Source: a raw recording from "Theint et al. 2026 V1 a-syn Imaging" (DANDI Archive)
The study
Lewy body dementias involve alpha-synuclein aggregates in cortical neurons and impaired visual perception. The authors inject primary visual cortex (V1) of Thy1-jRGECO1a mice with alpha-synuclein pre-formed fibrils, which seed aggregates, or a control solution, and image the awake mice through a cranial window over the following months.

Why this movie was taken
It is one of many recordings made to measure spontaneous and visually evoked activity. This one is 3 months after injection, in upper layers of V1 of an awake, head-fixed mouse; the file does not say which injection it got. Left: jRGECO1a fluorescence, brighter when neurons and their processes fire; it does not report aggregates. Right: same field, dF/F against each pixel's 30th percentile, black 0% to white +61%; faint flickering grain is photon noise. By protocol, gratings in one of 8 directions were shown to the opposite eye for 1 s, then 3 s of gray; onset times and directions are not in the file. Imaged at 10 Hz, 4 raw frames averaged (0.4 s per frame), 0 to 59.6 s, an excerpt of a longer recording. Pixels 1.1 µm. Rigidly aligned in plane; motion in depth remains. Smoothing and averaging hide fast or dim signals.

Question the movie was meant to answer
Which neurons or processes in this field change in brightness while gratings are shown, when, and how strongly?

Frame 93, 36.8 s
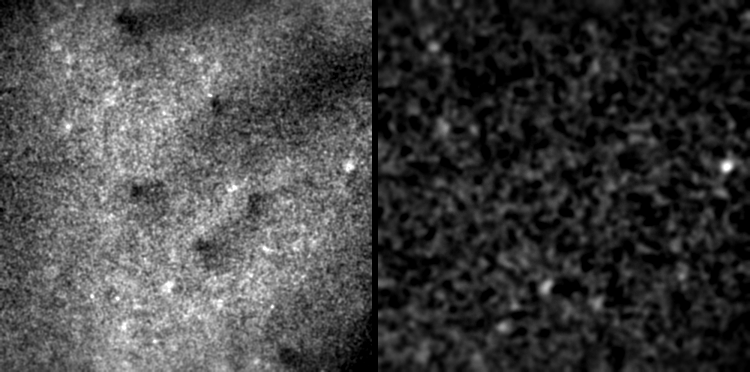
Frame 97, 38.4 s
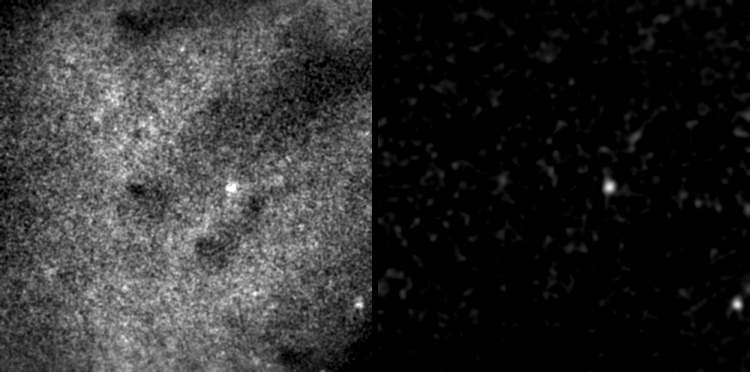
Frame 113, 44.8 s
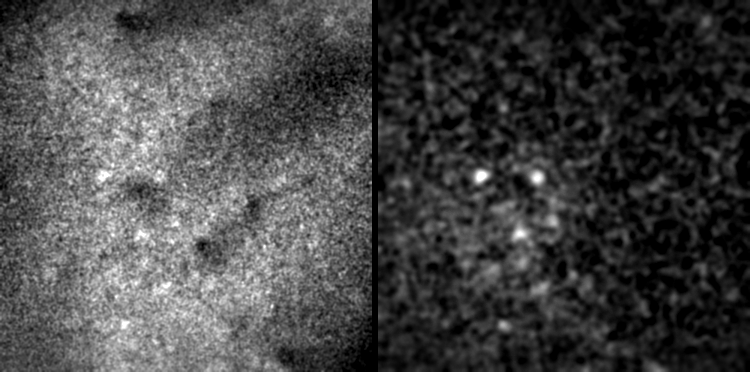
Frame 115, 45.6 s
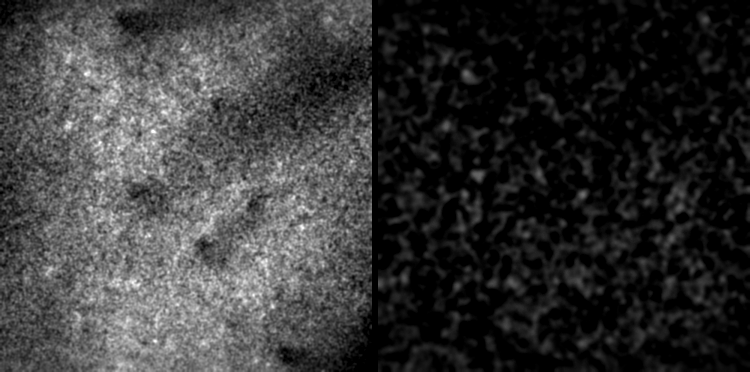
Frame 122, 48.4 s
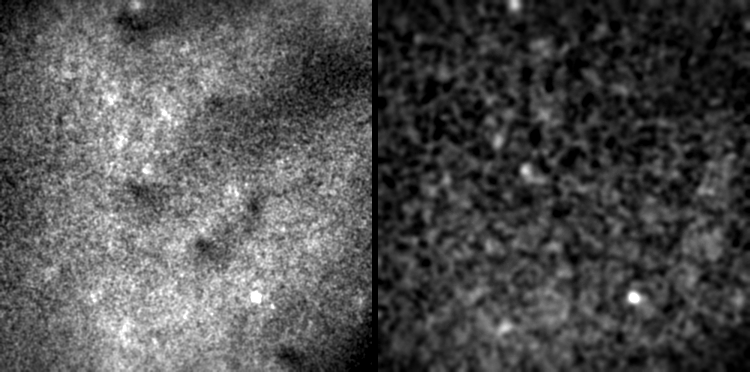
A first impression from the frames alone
Selective sites respond strongly in a cycle where the diffuse neuropil stays dark. Frames: after the deepest low of the movie (about 14% below baseline at 39.2 s), the left pair, a lower-left site and the bottom-edge site are near the top of the dF/F scale at 40.8 to 41.2 s. The background at 40.8 s is still almost black. In other cycles, such as 8.8, 16.4 and 48.4 s, sites fire together with a visibly raised neuropil. Inference: tuned processes and the diffuse signal may be gated separately. The diffuse signal (many weak inputs, arousal, long-range axons) could be reduced by brain state while strongly driven boutons keep their response. A plain alternative is that a normal neuropil step occurred on top of a lowered baseline.

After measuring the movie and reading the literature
Bright spots fire while background recovers from dip
In one stimulus cycle out of 15 a few small visual-cortex spots lit up strongly while the background looked dark, but the background was rebounding from a field-wide dimming just before, so this single cycle gives no good evidence that the two signals are controlled separately.

In upper-layer V1 of an awake mouse, small bright spots, probably axonal or dendritic processes, flash on a diffuse neuropil glow. The first reader noticed that around 40.8 s several spots were near maximal while the background looked black, and proposed separate gating. Stimulus times, pupil, running and an inert control are unavailable, so that mechanism is untested.

The spots are real: 5 of 5 measured sites reach 44-80% above baseline in frames 102-105. Three of five repeat significantly at 32 s (p 0.003-0.011). I infer that the eight directions ran in fixed order and that the 8 s and 40 s cycles showed the same grating. The lower-left site fires irregularly, so its grouping with the pair is partly coincidence.

The dark background is real but brief. At 39.2-39.6 s the whole field fell 12-15%, nearly equally in dim and bright tissue and without the patchiness of bright neuropil events. It rebounded to -2.2% at 40.0 s, then -3.1% at 40.8 s and +1.7% at 41.2 s, when the panel visibly brightens. From 39.2-40.0 s this cycle has the largest neuropil step of 15, +8.9%, meeting the reader's refutation. That number is fragile: most of the rebound came before most sites fired, and from 40.0 s alone the step is among the smallest.

A test less sensitive to the dip divides out the global level and asks whether the neuropil's patchy pattern is stimulus-specific. Over seven inferred same-direction pairs it is (p 0.0006). Of 14 other cycles, the 40 s cycle best matches its 32 s partner (r=0.26), and its pattern size ranks 8 of 15. Neuropil thus probably responded, though the match is modest. The low level is also what the cycle's start predicts.

Some measurements lean the other way. The 40 s cycle had the largest responses of 15 at several tuned sites. Over four same-direction pairs, site and neuropil changes are opposed (r=-0.77, n=4), and over eight preferred cycles site amplitude falls weakly with neuropil level (r=-0.38). These samples are too small to establish separation.

The plain reading is sensory drive added to a widespread fluctuation, as reported in mouse cortex (PMC6510533). What remains new is a one-cycle example, with the background exaggerated by fixed-baseline, clipped display. Whether the dip is neural or optical is unresolved. No other movie can test the specific claim; busy-but-dim frames occur in 4 of 5. The source paper could not be opened.

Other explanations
1. Separate gating of tuned processes and diffuse neuropil by brain state (about 10%). For: lowest neuropil level of 15 cycles; 3 of 4 tuned sites at their maximum across the 15 cycles, left-top, left-middle and bottom edge being highest and mid-field too; negative site-neuropil relations (r=-0.77, n=4; r=-0.38, n=8); small step from 40.0 s. Against: one cycle; level predicted by its start; patterned neuropil component present; low neuropil responses also follow 20 s and 36 s onsets (mean +1.6%, +1.5%) without a deep immediate dip. Missing: pupil, running, more repeats.
2. Optical or mechanical dip (laser power, axial motion, blood), hiding an ordinary response: about half as the cause of the dip; compatible with the main claim. For: uniform and onset within one frame. Against: structure stays sharp (correlation with median image 0.660, clip median 0.678). Fine noise scales as mean^-0.46, unlike a pure detector-gain change. The drop was not exactly proportional: dim bins fell slightly more (-16.9% vs -14.3% in frame 99).
3. True field-wide fall in activity with an additive response: about half as the cause of the dip. For: 9 of 13 frames below -6% fall 2.0-2.8 s into the 4-s cycle, like a post-response trough. Against: the 39.2-39.6 s frames do not, and the fall is fast and flat.
4. Photon noise or depth motion creating the site events (under 3%). Against: amplitude, multi-frame duration and 32 s repetition.

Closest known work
Nearest: PMC6510533 (opened, passages): in mouse widefield voltage and calcium imaging, ongoing fluctuations are often larger than visual responses and add to them. Same: evoked response on an independent widespread fluctuation. Differs: widefield, bilateral, many trials. Left as new here: only a one-cycle example at the scale of single processes.
PMC4534383 (opened, passages): shared variability as multiplicative gain plus additive offset; spikes, not neuropil.
PMC5519560 (opened, passages): V1 neuropil grating responses are reliable and direction-informative, with noise correlations coherent to at least 200 µm; cell-to-neuropil response ratio depends on brain state. It covers both the patterned neuropil component and the idea that discrete and diffuse signals vary differently; somata, OGB/GCaMP6s.
PMC7138610 (opened, passages): serotonergic input suppresses ongoing and evoked RCaMP signals separately; optogenetic, anaesthetised, widefield.
PMC12119086 (opened, passages): GFP signal in V1 falls at grating onset by haemodynamic occlusion; supports optical causes, but its population changes are about 1%, smaller than this dip.

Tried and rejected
Gross defocus or photon noise as a cause: rejected. Row banding: row profiles show whole-frame darkening. Neuropil mean step repeating at 32 s: no (r=0.11). Neuropil pattern repeating at 32 s: yes, 7 pairs, p 0.0006, but pair values run from -0.01 to 0.52. Population-pattern repeat at 32 s in other movies: negligible. Processing: averaging 4 raw frames could merge the dip's end with response onset and blurs which came first; the right panel's fixed percentile and black-at-0% clipping create the impression of a silent background; the 60 s excerpt gives only 1-2 repeats per direction. Rigid alignment cannot make the dip, but depth motion remains. Dark offset is recorded as 0 here, versus 88-92 in four of the other movies and 4 in one, so true percentages may be larger; a constant offset should leave cycle ranks unchanged. Neuropil values differ by up to about 0.4 point between checks because the site masks differ.

